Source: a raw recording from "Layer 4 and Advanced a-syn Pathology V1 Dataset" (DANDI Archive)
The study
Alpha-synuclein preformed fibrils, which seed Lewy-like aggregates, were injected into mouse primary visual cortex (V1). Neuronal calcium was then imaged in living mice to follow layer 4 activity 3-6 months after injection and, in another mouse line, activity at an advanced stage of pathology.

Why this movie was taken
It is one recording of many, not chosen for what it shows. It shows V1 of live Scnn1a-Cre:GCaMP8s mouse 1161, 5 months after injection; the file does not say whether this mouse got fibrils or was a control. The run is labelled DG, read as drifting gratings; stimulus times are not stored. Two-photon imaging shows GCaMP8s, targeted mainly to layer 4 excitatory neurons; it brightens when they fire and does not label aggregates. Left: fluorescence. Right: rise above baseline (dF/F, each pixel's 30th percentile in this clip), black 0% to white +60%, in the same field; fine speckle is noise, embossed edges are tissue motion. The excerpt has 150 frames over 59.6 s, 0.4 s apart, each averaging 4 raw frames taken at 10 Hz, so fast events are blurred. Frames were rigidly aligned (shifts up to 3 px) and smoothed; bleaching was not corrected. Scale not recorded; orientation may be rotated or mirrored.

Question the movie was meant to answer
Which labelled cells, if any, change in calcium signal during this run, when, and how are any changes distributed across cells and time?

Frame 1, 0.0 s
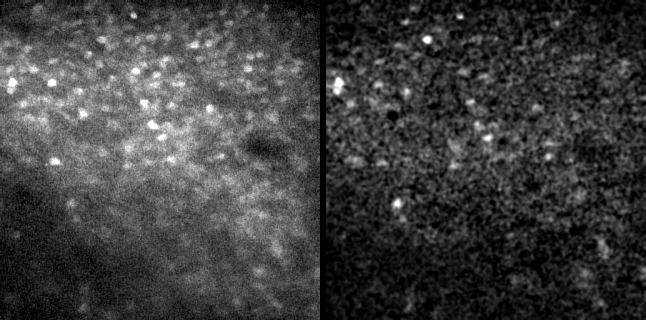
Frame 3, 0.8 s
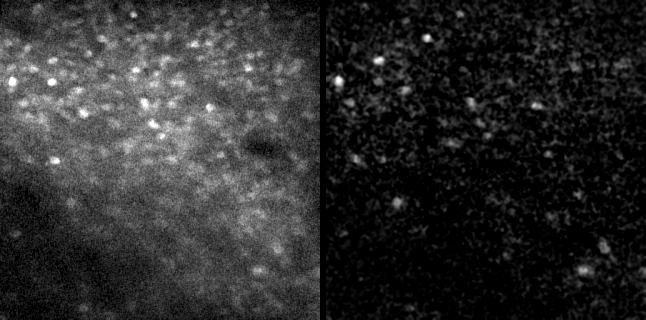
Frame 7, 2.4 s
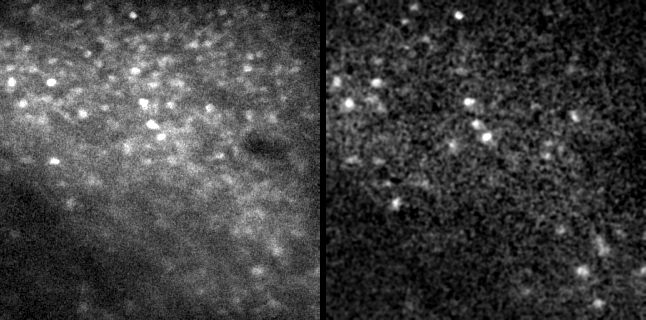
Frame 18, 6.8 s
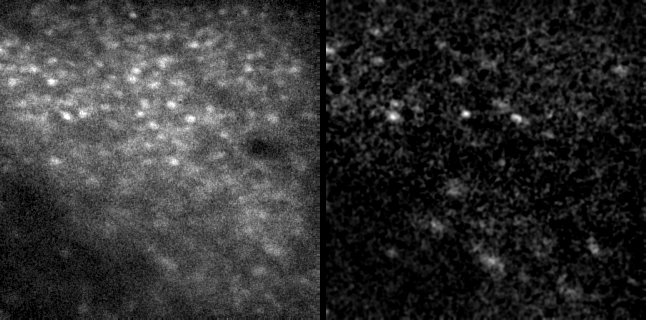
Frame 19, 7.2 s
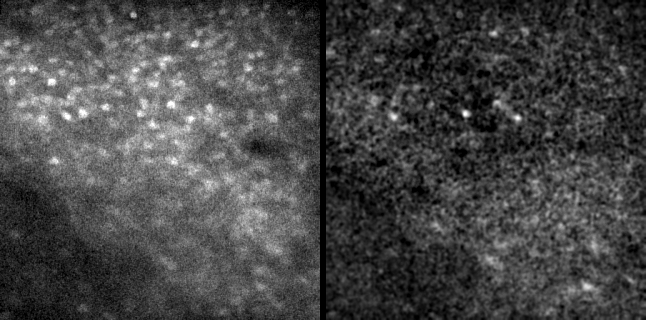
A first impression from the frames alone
A spatially spread set of cells active in the first 3 s seems to return together about 23 s later. Seen: the three central somata are raised at 0.0 s and 1.6-3.2 s. At 25.2-25.6 s the outer two are raised at the same sites, with only a weak middle cell. The dim isolated soma (0.0 and 2.4 s), one edge-group soma (2.4-3.2 s) and a far-margin soma (2.4 s) are also raised again at 25.2-25.6 s. The notes treated these as separate episodes. Sites were matched by eye on the contact sheets. Inference: the return of one grating direction, or replay of a recurrent ensemble, could re-recruit the same cells; chance overlap among many cells is possible. The gap is close to six 4 s cycles, but stimulus times are missing.

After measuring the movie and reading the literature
Same visual neurons light up again 24 seconds later
In one recording from a mouse's visual cortex, 12 of the 26 scattered cells active at about 2 seconds were active together again about 24 seconds later, where about 3 would be expected by chance; a repeat of the same moving pattern is the simplest but untested cause.

The test that would name the cause, aligning to the stimulus and running logs, cannot be run: neither is stored. What can be settled is whether the cells really return.

They do, in one pair of episodes in one movie. Of 137 active cells, 26 were up near 2 s and 17 near 25 s; 12 were in both, where about 3 are expected. Five of the six sites that the first reader named return; the middle trio cell does not. The population pattern matches between 1.2-3.2 s and 25.2-27.2 s with r=0.38-0.51 by detrending, against a shuffled 95% level of 0.14-0.24, and also beats a null that keeps each cell's phase on a 4 s beat (0 of 1000). It rests mostly on those 12 cells; 14 of the 26 did not return. With stricter cell selection or the noticed cells removed, some versions lose family-wise significance. There is no general 24 s period.

Could the making of the movie produce it? Averaging four raw frames blurs fast events but cannot move activity by 24 s. Per-pixel baselines were not used; traces came from the fluorescence panel. The clip starts inside the first episode, so its onset is unseen, and bright cells in a few places clip. No frames repeat and residual shifts are at most 0.5 px. Somata without clear transients show at most a borderline return (r=0.21, p=0.048 high-passed; 0.10, p=0.33 detrended), so a small focus contribution is not excluded.

Why do the cells return? Population patterns carry a 4 s beat in five of five grating runs and not in the one spontaneous run processed in the same way. The two episodes lie six beats apart. Significant recurring pairs sit on the beat in 4 of 6 cases here and 12 of 16 in one other mouse, but only 2 of 9 in the same mouse's earlier run. Pair correlations are weakly preserved over a month. Cells with stable tuning meeting a returning grating would give this; that the beat is the stimulus cycle, and the direction the same, is inference.

An internal ensemble or behavioural state remains possible: patterns also recur in the spontaneous run, the third event near 39 s is off the beat, lags scatter between cells, and the set was not special at 4 months, where nine cells could be matched. Fibril effects cannot be judged.

No paper for this dataset was found. Nearest is PMC11015011, orientation-selective ensembles across grating repeats in layer 2/3. What remains new is one example in layer 4-targeted cells: real, but ordinary.

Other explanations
1. Internally generated ensemble or behavioural state (running, whisking, arousal), perhaps on top of gratings: about 28%, inferred. For: recurrence above shuffles also in the spontaneous run; off-beat third event; scattered lags; the 12 cells stay correlated outside both episodes (high-passed r=0.22 vs null 0.04; 0.18 with 36-42 s also removed), although shared tuning predicts that too. Against: 24.0 s lag and the beat seen only in grating runs.
2. Focus or brain motion, or slow drift, as the main cause: about 10%. Against: shifts <=0.5 px, quiet-structure correlation 0.917-0.920 vs 0.924 overall, 14 first-only and 5 second-only cells, effect survives high-pass, inactive somata give 0.10-0.21 against 0.38-0.51 in active ones. For: that inactive-soma value is borderline (p=0.048 high-pass), quiet-pixel similarity is high, and 3 of 12 cells had baselines 17-18% higher early. A small contribution is not excluded.
3. Chance overlap: under 2% for the full set.
4. Fibril pathology: cannot be assessed; injection status unknown.

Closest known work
Nearest: PMC11015011 (passages opened): L2/3 mouse V1, awake, random repeats of gratings in eight directions; ensembles are orientation selective with small trial-to-trial variability. Same: distributed V1 cell sets returning during gratings. Differs: layer 2/3, known stimulus times, no fibril study. Left as new: only one example in Scnn1a-targeted (mainly layer 4) cells of a fibril-study mouse, without stimulus times.
PMC8376248 (passages opened): V1 L2/3 ensembles in spontaneous and evoked runs, frame-vector similarity and circular-shift surrogates, some stable for weeks. Same kind of test; different layer and time scale.
PMC6971207 (passages opened): calcium imaging of Scnn1a-Cre layer 4 V1 neurons with gratings; response plasticity, no ensemble recurrence in the passages read.
PMC8643497 (passages opened): fibril-seeded mice, S1 L2/3, raised activity and whisking-associated correlations; not V1 or L4, no ensemble recurrence in the passages read.

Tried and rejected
A first circular-shift null let windows at opposite ends of the clip become neighbours and gave a meaningless family p=0.6; replaced by limiting lags to 10-44 s. A whole-movie lag average showed no excess at 23-24 s; that null keeps each cell's own periodicity and the event is one pair of windows, so it neither supports a fixed 24 s period nor removes the pair. Top-pair lag phase was concentrated on 4 s multiples in this movie (R=0.52) and in mouse 1152 (R=0.56) but not in the three other grating runs. Registration to the other 5-month run of this mouse gave only a weak peak (0.124 vs 0.118) and was not used.

